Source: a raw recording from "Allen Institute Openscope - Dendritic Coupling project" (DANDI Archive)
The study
Awake head-fixed mice, free to run on a wheel, view Gabor-patch sequences and natural movies whose patterns are violated in later sessions. The project asks whether coupling between apical dendrites and somata of cortical pyramidal neurons depends on how well visual input matches predictions.

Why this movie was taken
It is one of many recordings, not chosen for what it shows, and may be uneventful. Male mouse 660986 (Rbp4-Cre;Camk2a-tTA;Ai93, 80 days old), anteromedial visual area; layer 5 pyramidal neurons express GCaMP6f (brighter when calcium rises). Two planes were imaged simultaneously by two-photon at 11.2 Hz: left, nominal depth 24 µm, aimed at apical dendrites; right, 371 µm, aimed at cell bodies. Bright cells can ghost at the same spot in the other panel (crosstalk). Blank screen 0-9.9 s, then regular Gabor sequences to 42.5 s (four 0.3 s images, 0.3 s blank, every 1.5 s), no violations. Mean running speed was 1-3 cm/s from about 8.5 to 17 s, otherwise about 0. The 160 frames span 0-42.55 s (about 0.27 s each), each averaging 3 raw frames, so fast events are blurred. Motion-corrected and denoised by the authors; fixed contrast per panel, gamma 0.7. Scale not recorded; orientation may be rotated or mirrored.

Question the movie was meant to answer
How, if at all, does calcium signal in each plane vary over time, and with the visual stimulus or running?

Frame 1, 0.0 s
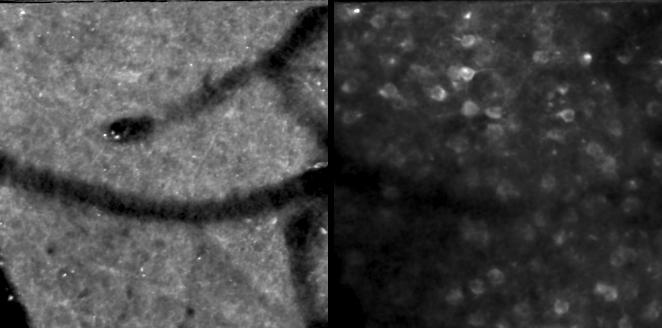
The layer 5 pyramidal neurons of the anteromedial visual area are seen here at two levels: apical tufts near the pial surface and, about 350 µm below, cell bodies. Tuft branches in layer 1 are known to receive much long-range and feedback input, while somata integrate it with basal input and fire. GCaMP6f reports the calcium that enters with spikes or dendritic events, so the experiment asks how tightly these compartments track each other as gratings become predictable, and whether running changes that.

The shallow plane shows a dense felt of fine processes with few separable branches, so its signal pools many neurons. Unlabelled surface vessels cut dark channels through it, and the largest shadows the cell bodies below. The bright puncta by the vessel pocket are possibly autofluorescent perivascular cells.

Many somata appear as rings because the indicator is largely excluded from the nucleus. A few are much brighter, but one frame cannot separate activity from expression level. A bright shallow patch lies directly over the brightest pair of somata, so it is probably crosstalk rather than active tuft.

The screen is blank and the mouse still, making this a baseline for spontaneous activity.

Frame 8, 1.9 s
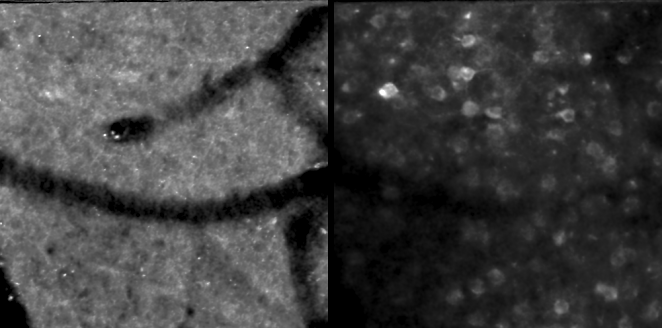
One layer 5 pyramidal neuron fires spontaneously. A soma left of the central bright group is near its resting level through 1.3 s, brightens by 1.6 s and is brighter still at 1.9 s, while most neighbours stay steady. Calcium climbing across successive frames suggests a burst of several action potentials opening voltage-gated calcium channels, rather than a single spike, though spikes cannot be counted here. With the screen blank and the mouse still, ongoing network input is the likely drive.

A patch appears in the tuft plane directly above this cell as it peaks. That co-location and timing fit crosstalk, so it is not evidence that the dendrites joined in; the rest of the tuft felt shows no clear change.

Other cells are recovering: a soma just right of the active one and another in the upper corner lose signal early, and the bright pair fades more gradually. Their initial brightness was therefore partly recent activity, not just expression level, with calcium now being cleared.

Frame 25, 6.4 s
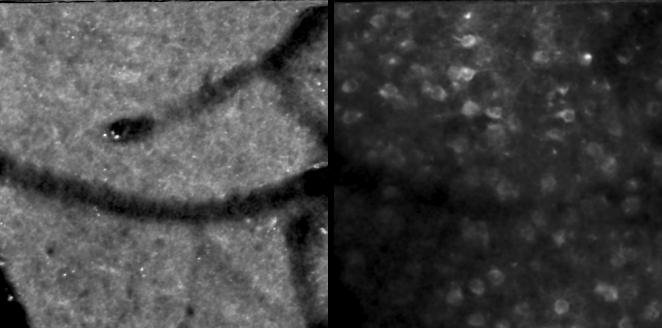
Layer 5 neurons fire sparsely and one after another rather than as a synchronised population. The cell active at 1.9 s has lost most of its signal by 2.4 s and is back to a dim ring by 2.7 s. A soma with a visible process, above the central bright group, has already flared to saturation by 2.1 s, with a weak, brief rise in a cell at the left edge. At 3.2 s a compact cell farther right and another beyond the large vessel brighten; a weaker rise appears in the upper left at 4.8 s. By 6.4 s most of these cells are near baseline.

The smaller transients fade within about 0.8 s, consistent with short bursts followed by calcium extrusion and buffering, plus GCaMP6f's own decay. The two brightest cells lose half their signal that fast but keep a tail for 2-3 s, so residual spiking or slow clearance of a large calcium load is probable there. With a blank screen and no running, each cell's recurrent input probably crosses threshold at different moments.

Tuft-plane spots over the two brightest somata appear with them at 2.1 and 3.2 s, again favouring crosstalk; no branch lights up, though single-branch events could be hidden. The central bright pair now holds steady, so its remaining brightness may reflect expression or tonic firing.

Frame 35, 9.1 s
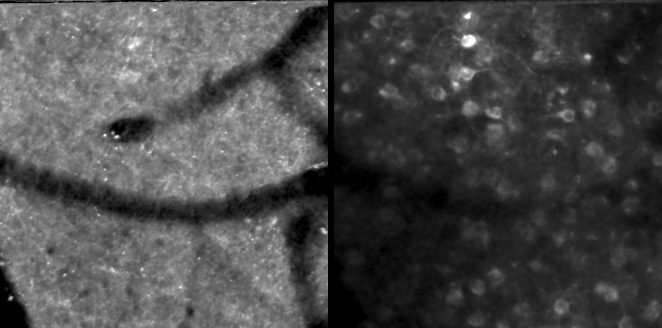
One layer 5 neuron stays active for longer than any cell so far. The soma with the visible process, which saturated at 2.1 s, flares again between 6.4 and 7.0 s, fades partway, then strengthens at 9.1 s. The second flare is about as strong as the first, judging by the size of its crosstalk patch, but its calcium never returns to rest in between, suggesting a large burst followed by continued spiking. Thin neurites around it become slightly clearer from 7.2 s, probably because spikes drive calcium into nearby processes, though their origin is not traceable throughout. The tuft-plane patch above it rises and falls with the soma, as expected from crosstalk.

A soma near the large vessel brightens briefly at 7.8 s. By 9.1 s several scattered somata rise together, tuft-plane puncta become more numerous, and the diffuse signal of both planes has climbed by about a tenth since 8.6 s. This follows running onset near 8.5 s while the screen is still blank, so arousal or motor-related input is a plausible drive, but not vision. A slight focus shift from movement could also contribute, and one onset cannot establish the link.

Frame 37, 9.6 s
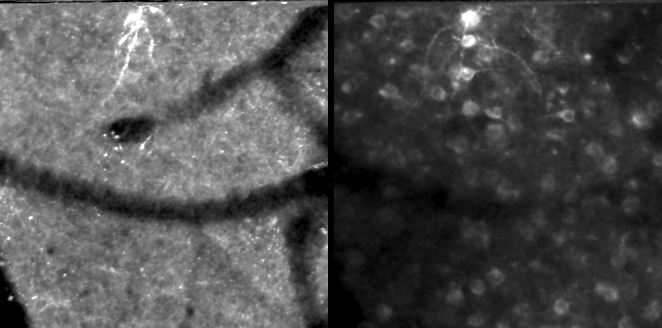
One apical tuft now shows a large dendritic calcium event, together with a soma below it. Several branches converging at the upper border of layer 1 are faint at 9.1 s, strong by 9.4 s and peak at 9.6 s. Crosstalk from a compact soma cannot draw such branches, and they brighten far more than the felt around them.

The uppermost soma in the lower plane rises in the same frames: it has begun by 9.1 s, is about two-thirds of the way up by 9.4 s and is near its peak at 9.6 s. Arching neurites around it climb and peak with it. Branches and soma therefore start together at this frame rate, which fits one neuron whose back-propagating spikes engage a regenerative calcium spike in the tuft. The 0.27 s frames cannot show which end led, and the trunk between them is untraced.

The event rides on a broader change: by 9.6 s the diffuse signal has risen by nearly a fifth in both planes since about 8.5 s. Another soma, far to the right, brightens at 9.6 s, and a short process beside the vessel pocket by 9.4 s. Running continues with a blank screen, so arousal or internal input is plausible and visual drive unlikely, although a small focus change could add to the diffuse rise.

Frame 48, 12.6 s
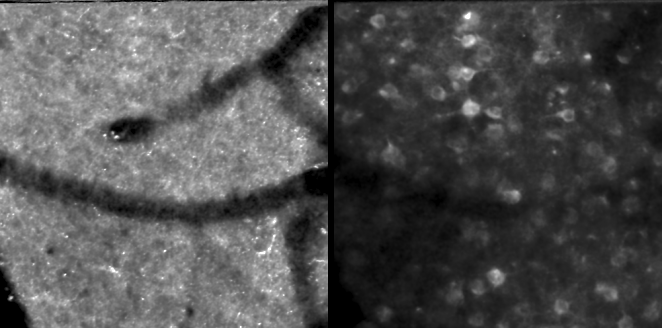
The tuft event ends quickly while the somata below stay loaded with calcium. By 10.2 s the tuft branches are fading, and by 10.7 s mainly two round patches remain, directly over the two uppermost somata, so this residue is probably crosstalk. Thin branches probably clear calcium faster because of their high surface-to-volume ratio. The second soma peaks around 10.2-10.7 s just as the arching neurites fade, making the uppermost cell their likelier owner.

Gabor sequences began at 9.9 s, yet the diffuse signal of both planes, already raised since running began, does not step up; it sags slightly until 11.5 s and climbs only later, to about a quarter above the pre-running level at 12.6 s. Cells still take turns: one in the upper left flares at 11.0 s with its crosstalk patch, one beside the large vessel at 12.0 s, then several more brighten at 12.6 s, including the central soma. With few sequences shown and running continuing, visual drive cannot be separated from ongoing activity.

In the tuft plane, a short branch below the large vessel is bright at 10.2-10.4 s and another segment brightens at 12.6 s, without bright somata directly underneath. These are probably real dendritic signals, perhaps from neurons whose bodies lie to the side or outside the imaged plane.

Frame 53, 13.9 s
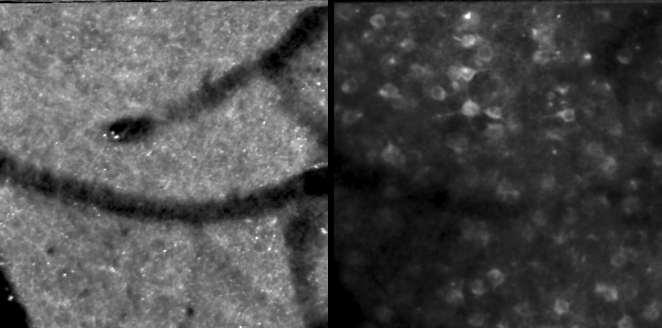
A brief spell of shared activity passes through both levels, then the network goes quieter. A central soma and a tapered pyramidal soma to its left start to rise at 12.6 s and peak together at 12.8 s, and the left cell's process brightens with its body, as expected when a burst of spikes drives calcium into the proximal dendrite. Thin branches in the upper left of layer 1 and others below the large vessel light up in the same frames, and the diffuse signal of both planes peaks at about 30% above its level before running. The branches' elongated shape and the lack of matching somata beneath argue for real dendritic calcium, but one coincidence cannot assign them to either cell.

The upper-left branches largely fade by 13.1-13.4 s, while the left soma takes until about 13.9 s, again suggesting faster clearance in thin dendrites. The branches below the large vessel also subside, and the diffuse rise halves by 13.6 s.

If sequences repeat regularly from 9.9 s, this peak is reached near the end of the blank before the 12.9 s onset, and the quiet follows during images. That weakens simple image-onset drive, though one cycle proves little. Mean running speed falls from about 3 to 1 cm/s at about this time, so reduced locomotor drive could contribute to the lull.

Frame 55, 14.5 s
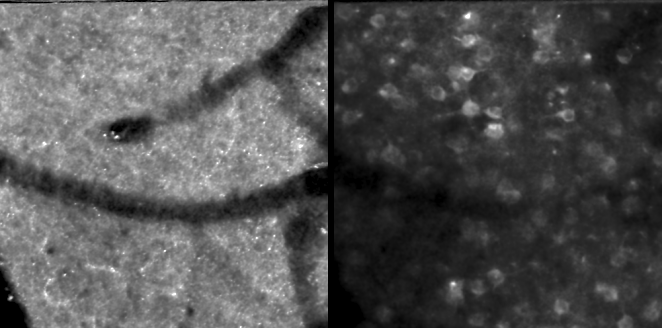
The quiet spell ends as new layer 5 neurons and thin layer 1 branches become active in turn. A cell in the upper right of the somatic plane flares at 14.2 s and is already fading by 14.5 s. Then the soma just below the central bright group and another in the lower field brighten abruptly, fitting brief spike bursts.

At 14.5 s, several winding branches below the large vessel light up in layer 1, and a faint long process appears between the two vessels. Their elongated shapes argue against crosstalk from compact somata. The lower branches surround the spot above the newly active lower soma, so they could be its tuft, driven by back-propagating spikes or local input, but no connecting trunk is visible. The diffuse signal also climbs in both planes, from about 15% above the pre-running level at 13.9 s to 27% at 14.5 s. Strong events are thus confined to a few cells and branches, while weaker activity in many fine processes, or a small change in focus, lifts the background.

As at 12.8 s, activity returns near the blank-to-sequence transition, but different cells dominate and running continues, so stimulus locking remains unproven.

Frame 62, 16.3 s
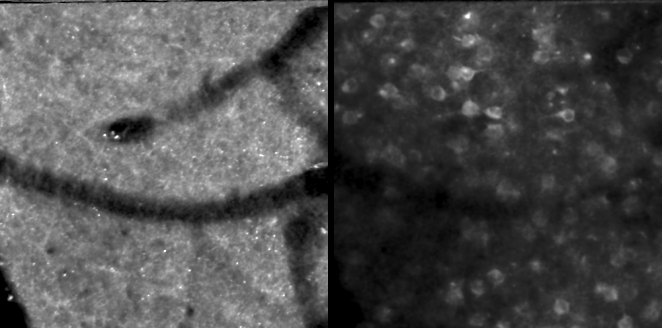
Layer 1 dendrites reach a short, widespread peak, then strong events lapse at both levels. At 14.7 s the long process between the vessels becomes a bright, beaded branch, and another lights up across the large vessel, while the lower winding branches stay active. The diffuse signal peaks in the same frame, about 30% above the pre-running level in both planes. By 15.0 s the two new branches have lost about half their signal or less and the winding ones are weakening.

A soma in the lower right flares at 14.7 s, directly beneath the new branch below the vessel, and stays bright at 15.0 s. It is a plausible owner, with back-propagating spikes loading its tuft, but the connection is untraced and several tufts may be involved. The lower soma first seen at 14.5 s peaks at 14.7 s and outlasts the winding branches, again fitting slower somatic clearance.

A cell at the lower edge flares at 15.3 s, fading by 15.5 s when a short layer 1 segment is visible; both are down by 15.8 s. The next sequence should start near 15.9 s, yet few cells rise by 16.3 s and the diffuse signal keeps sinking, to about 18%, while running continues. That weakens the suggested tie to sequence transitions, and the raised background shows the tissue has not returned to its state before the run.

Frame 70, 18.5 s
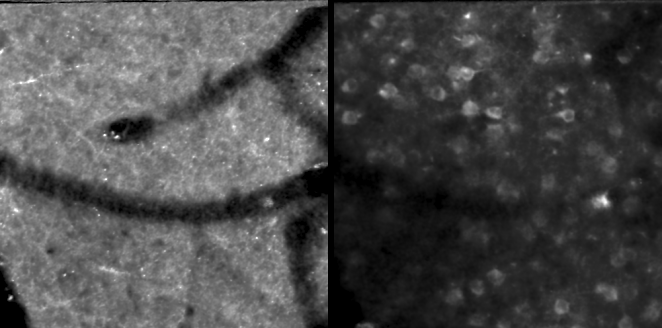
One layer 1 dendrite undergoes a strong, sustained calcium event. A thick branch beside the vessel pocket and a thinner one nearby are faint at 16.9 s and light up along their lengths by 17.1 s, as do processes at the lower left edge. The thick branch stays bright at 17.4 s, dims by 17.7 s and is faint by 18.5 s, probably reflecting a regenerative dendritic spike or burst-driven back-propagation.

A soma slightly to its left peaks one frame earlier, at 16.9 s, is already declining at 17.1 s and is near rest by 17.4 s. If it owns the branch, spikes came first and dendritic calcium then outlasted somatic calcium, so the faster dendritic clearance suggested earlier is not a general rule.

Several somata rise together at 17.9 s, including one left of the central group and one in the upper left. A second tuft branch, in the upper left of layer 1, flares at 18.2 s and weakens by 18.5 s; ownership is again untraced. The soma flaring on the right at 18.5 s casts a patch inside the vessel shadow above it, strong evidence for crosstalk.

Running stops near 17 s. Individual events continue, so locomotion is not required for them, but the diffuse signal of both planes falls from about a fifth above its pre-running level at 17.1 s to about 12% at 18.5 s.

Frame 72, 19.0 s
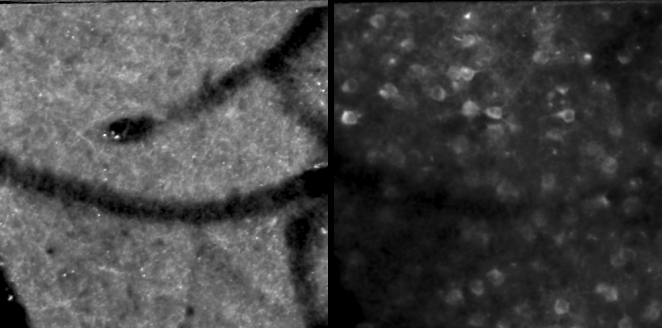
Layer 1 goes quiet as calcium is cleared from its active branches, while the somata below keep taking turns. The upper-left tuft branch and the short lower segment, both still visible at 18.5 s, have returned to the level of the surrounding felt by 18.7 s. No new branch replaces them by 19.0 s. The diffuse signal also drops, from about 12% to 4% above its level before the run, about 2 s after the mouse stopped.

The right-hand soma loses much of its signal by 18.7 s and is nearly back to baseline by 19.0 s, consistent with a short spike burst that has ended, followed by calcium buffering and extrusion. Its patch inside the vessel shadow fades in step, confirming that it was crosstalk.

A soma at the left edge fires a second burst: after a first rise at 17.9-18.2 s and a dip at 18.5 s, it strengthens at 18.7 and 19.0 s, with no branch clearly lighting up in the tuft plane. Its apical dendrite may be inactive, outside the field or too dim to separate. If sequences repeat as stated, the second rise begins in the blank just before the 18.9 s onset, so that onset probably did not trigger it.

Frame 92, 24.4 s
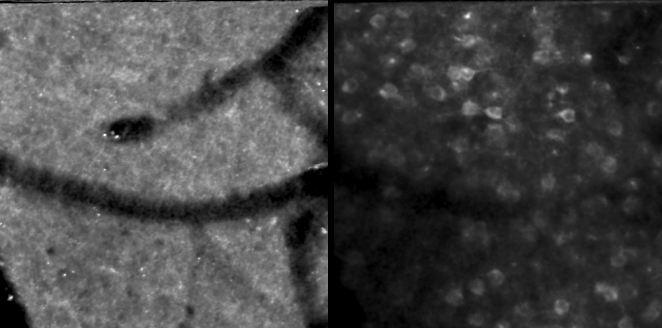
One layer 5 neuron fires a very strong burst in the same frame as a set of layer 1 dendrites, after which both levels become quiet. The right-hand cell of two neighbouring central somata is near rest at 21.1 s, but by 21.4 s its body is saturated and its proximal processes stand out, as expected if many spikes load the soma and nearby dendrites together. It decays steadily from 22.2 s and is near baseline by 23.5 s, so the burst was not sustained.

The compact tuft-plane patch above it matches crosstalk. Thin layer 1 branches do not: at 21.4 s two long ones reach in from the left edge, with shorter segments nearby and near the upper border. They dim by 21.7 s and are gone by 22.5 s, well before the soma. They could be this cell's tuft, driven by back-propagating spikes, but a single coincidence cannot assign them.

Earlier, the left-edge soma recovers as a neighbour flares at 19.5 s, when upper-left and lower-left processes also brighten; a top-edge soma follows, peaking near 21 s. Two other cells rise briefly at 21.9-22.2 s, and one of the bright pair above the central cells at 22.7 s. The mouse is still. The 21.9 s onset thus precedes a few small events, but the diffuse signal stays flat and little follows the 23.4 s onset, arguing against a strong population response.

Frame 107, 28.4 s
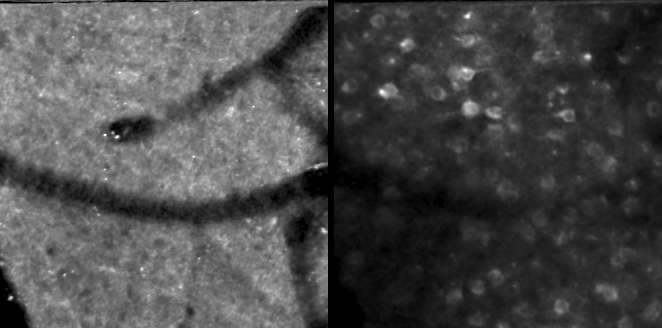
Layer 5 neurons leave the quiet spell through separate bursts in a few cells, not a shared response. A soma left of the central pair, at rest at 25.7 s, brightens by 26.2 s, fades by 27.0 s and rises again by 28.4 s. The right-hand cell of the central pair starts to rise at 26.2 s and peaks at 26.8 s. An upper-left neighbour saturates at 27.0 s, is already dim by 27.8 s and remains slightly raised at 28.4 s, consistent with many spikes followed by calcium clearance. By then the left-hand cell of the central pair has also brightened. Neighbours firing within about a second of each other could share input, or could coincide by chance.

The round tuft-plane patch over the saturated soma appears and disappears with it, as crosstalk would. A small spot at the upper-left border of layer 1 at 27.0 s has no obvious matching soma and may be dendritic. No clear branch appears, and the diffuse signal rises only modestly, by roughly a tenth in both planes by 28.4 s, with the mouse still.

With onsets expected at 24.9, 26.4 and 27.9 s, the left soma's first rise falls late in a sequence or in the blank, and its second near or soon after an onset. That argues against rigid stimulus locking, though two events are few.

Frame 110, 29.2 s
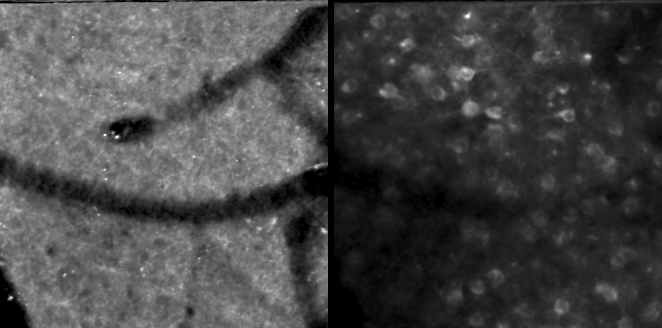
Calcium is now being cleared from the recently active layer 5 neurons, and little new firing replaces it. The soma left of the central pair loses its brightest part by 28.6 s and fades further through 28.9 s, ending as a moderately bright body at 29.2 s. Its upper-left neighbour and the left-hand cell of the central pair also decline. This graded fall fits bursts that have ended, with extrusion, buffering and GCaMP6f decay shaping the tail.

One blurred soma between these cells and the central bright group rises modestly at 28.9 s and is brighter at 29.2 s. Its soft outline suggests it sits slightly out of the focal plane, so the size of its response is hard to judge.

The tuft plane shows no clear branch event. If sequences repeat as stated, images were on screen for most of this decline, so the visual input did not sustain these cells' firing. The late riser is a single cell and cannot establish stimulus timing.

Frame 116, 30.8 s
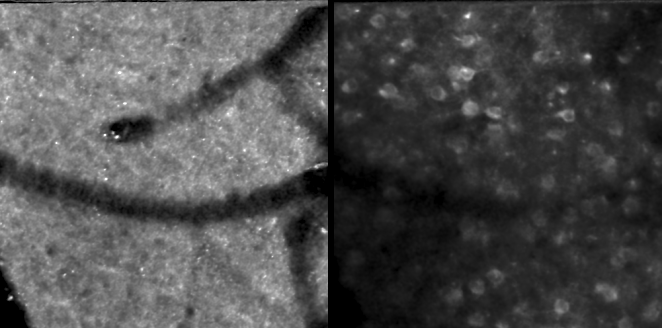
Individual layer 5 somata stay largely quiet through a whole stimulus cycle, with calcium clearance as their main process, while the diffuse signal drifts up. The blurred soma that was rising at 29.2 s loses its signal within about half a second and is only a faint outline by 30.8 s, so its response was brief, consistent with a short burst rather than sustained firing. The other recently active cells nearby hold near their resting rings.

From 29.7 to 30.8 s the background brightens by about an eighth in both planes, tuft-plane puncta become more numerous at scattered sites, and a small soma at the upper right brightens slightly. The mouse is still, so running does not explain it. If the sequences repeat as stated, a full set of four images ran from about 29.4 to 30.6 s, so weak activity spread over many fine processes could follow the images, but spontaneous activity or a slight focus change would look the same, and one cycle cannot decide. The puncta trace no branch, and no soma shows the strong flare that a vigorous shared response would be expected to produce.

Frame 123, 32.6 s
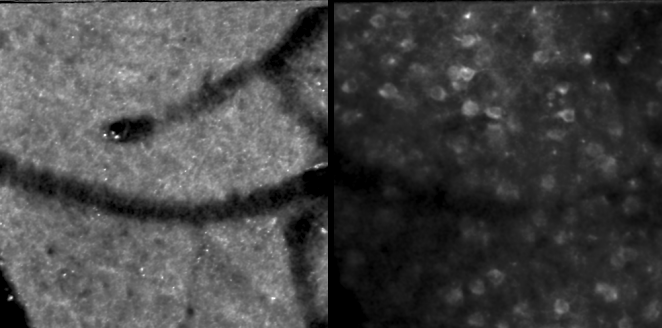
One layer 5 neuron at the top edge of the somatic plane fires during an otherwise quiet stimulus cycle. It is the cell that flared near 21 s; it rises from 31.3 s, peaks at 31.8-31.9 s and is close to rest by 32.6 s, a slower and weaker transient than its first, fitting a modest train of spikes. The central pair and the other recently active cells stay close to their resting rings, and no layer 1 branch lights up. If sequences repeat as stated, images ran from about 30.9 to 32.1 s and the next began near 32.4 s, without a clear shared response, though sparse single spikes could be missed.

The scattered tuft-plane puncta at 30.8 s persist to 31.0 s, then mostly fade together by 31.6 s without tracing a dendrite. The diffuse signal of both planes sinks over the same period, from about 17% above its early level to 11% and then 5% by 32.6 s. A common, gradual fall at both depths fits either waning network activity or a small focus or brightness change; the puncta alone do not decide between them.

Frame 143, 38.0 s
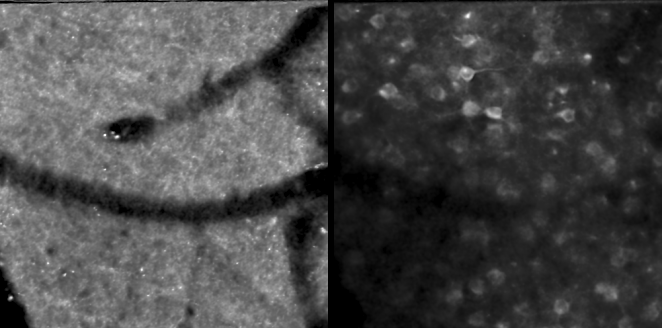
Layer 5 firing picks up again in a few cells. A soma in the upper right brightens at 33.5 s and is near rest by 34.3 s, fitting a short burst; a small cell beside the bright pair above the central cells follows at 33.8-34.0 s, and the top-edge soma rises weakly near 35.9 s. At 36.7 s the right-hand cell of the central pair flares strongly, and in the next frame, 36.9 s, a cell well left of the pair flares while the right-hand cell's partner rises more weakly. By 38.0 s the left cell has lost most of its signal while the pair stays somewhat raised, so their firing probably differed in strength or duration. Shared input could explain the near-coincidence, but so could chance.

If sequences repeat as stated, the first of these flares falls in the blank before the 36.9 s onset, so that image did not trigger it; the other two coincide with the onset. Onsets near 33.9 and 35.4 s bring no comparable rise, so reliable locking is not shown.

From 36.1 s a thin process of a soma above the pair becomes clearer as adjacent cell bodies soften, suggesting a small depth shift as much as calcium. No clear layer 1 branch event accompanies these bursts.

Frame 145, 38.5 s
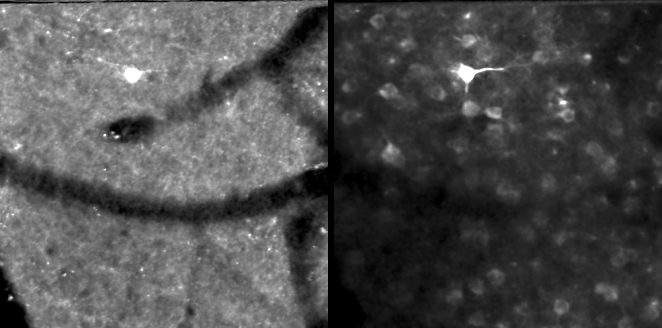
Two layer 5 neurons burst in close succession, and thin layer 1 dendrites become active with the second. A soma above the central pair, with a long lateral process, goes from a resting ring at 38.0 s to a filled body at 38.3 s; it is not the cell with a process that was active between 2 and 10 s. By 38.5 s calcium also stands out in its lateral process, a descending one and short stubs, as expected when many spikes invade the proximal neurites. A tapered pyramidal soma farther left starts one frame later, at 38.5 s, with its process. A small compact element in the right-hand cluster brightens then too.

The round tuft-plane patch above the first cell is crosstalk. At 38.5 s a thin broken line running up and left from that patch, and segments toward the upper border, are not: they have no counterpart among the first cell's processes. Most of these segments are the same ones that lit at 12.8 s, when the tapered cell fired and this first cell did not. They were not clearly active at other times. Their more likely owner is therefore the tapered cell, its tuft loaded by back-propagating spikes or a dendritic spike, although the link is inferred from two matching events, not traced.

The first burst starts just before the expected 38.4 s onset, so images did not start it. Diffuse signal in both planes is up by about a sixth to a fifth, with the mouse still.

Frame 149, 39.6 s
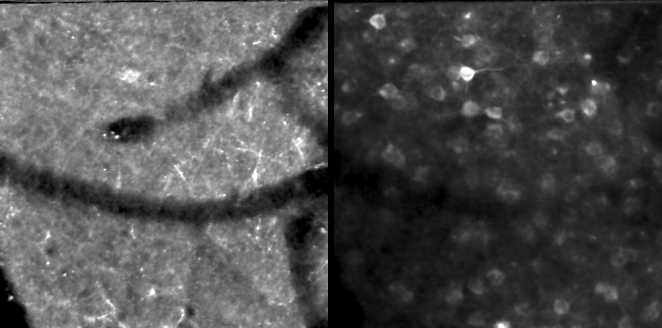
Layer 1 dendrites become widely active as the large somatic burst winds down. The cell above the central pair stays filled through 39.1 s, then regains a ring-like body, and its lateral process dims. The tapered pyramidal cell peaks at 38.8 s. The upper-left layer 1 branches that lit with it now, and with it at 12.8 s, are still strong at 38.8 s and mostly gone at 39.1 s, while the soma keeps more than half its rise, so if they are its tuft, the thin branches cleared calcium first both times. A cell above it and one below it flare briefly at 39.1 s.

Faint branches between the vessels at 39.1-39.3 s become a bright, crossing network by 39.6 s, joined by branches below the large vessel. Their shapes exclude somatic crosstalk. Two right-hand somata rise by 39.6 s, and an upper-left and a lower-edge soma flare then, so several neurons probably contribute through back-propagating spikes or shared tuft input.

The diffuse signal stays nearly a fifth above its early level in both planes. The mouse is still, so this state does not need running, and the peak falls at the end of the images, so it is not a simple onset response.

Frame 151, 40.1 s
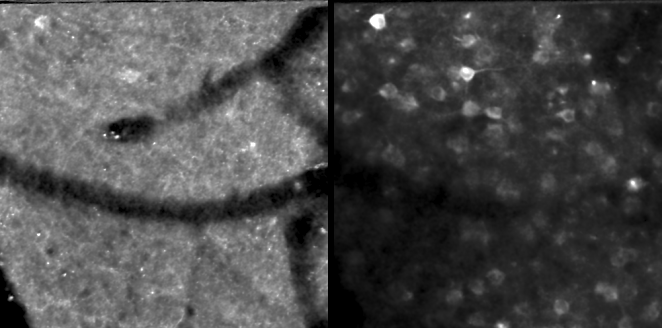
Layer 1 now clears its calcium within about half a second, while somatic firing passes to other neurons. The crossing branches between the vessels still hold about two-thirds of their peak at 39.9 s and those below the large vessel almost nine-tenths, but both are near or below a quarter by 40.1 s, merging back into the felt. Such a collective decline suggests that a brief shared drive or near-synchronous bursts ended, with thin dendrites then extruding calcium quickly.

The upper-left soma, already rising at 39.6 s, saturates by 39.9 s and stays filled at 40.1 s, probably through continued spiking or slow somatic clearance. The patch above it is crosstalk. A cell farther down on the left rises more modestly, while one right-hand soma and the lower-edge soma decline. Another right-hand cell flares at 40.1 s and ghosts inside the vessel shadow.

With the next sequence expected near 39.9 s, only the last burst clearly follows onset; the network's decay shows that onset did not sustain the tuft activity.

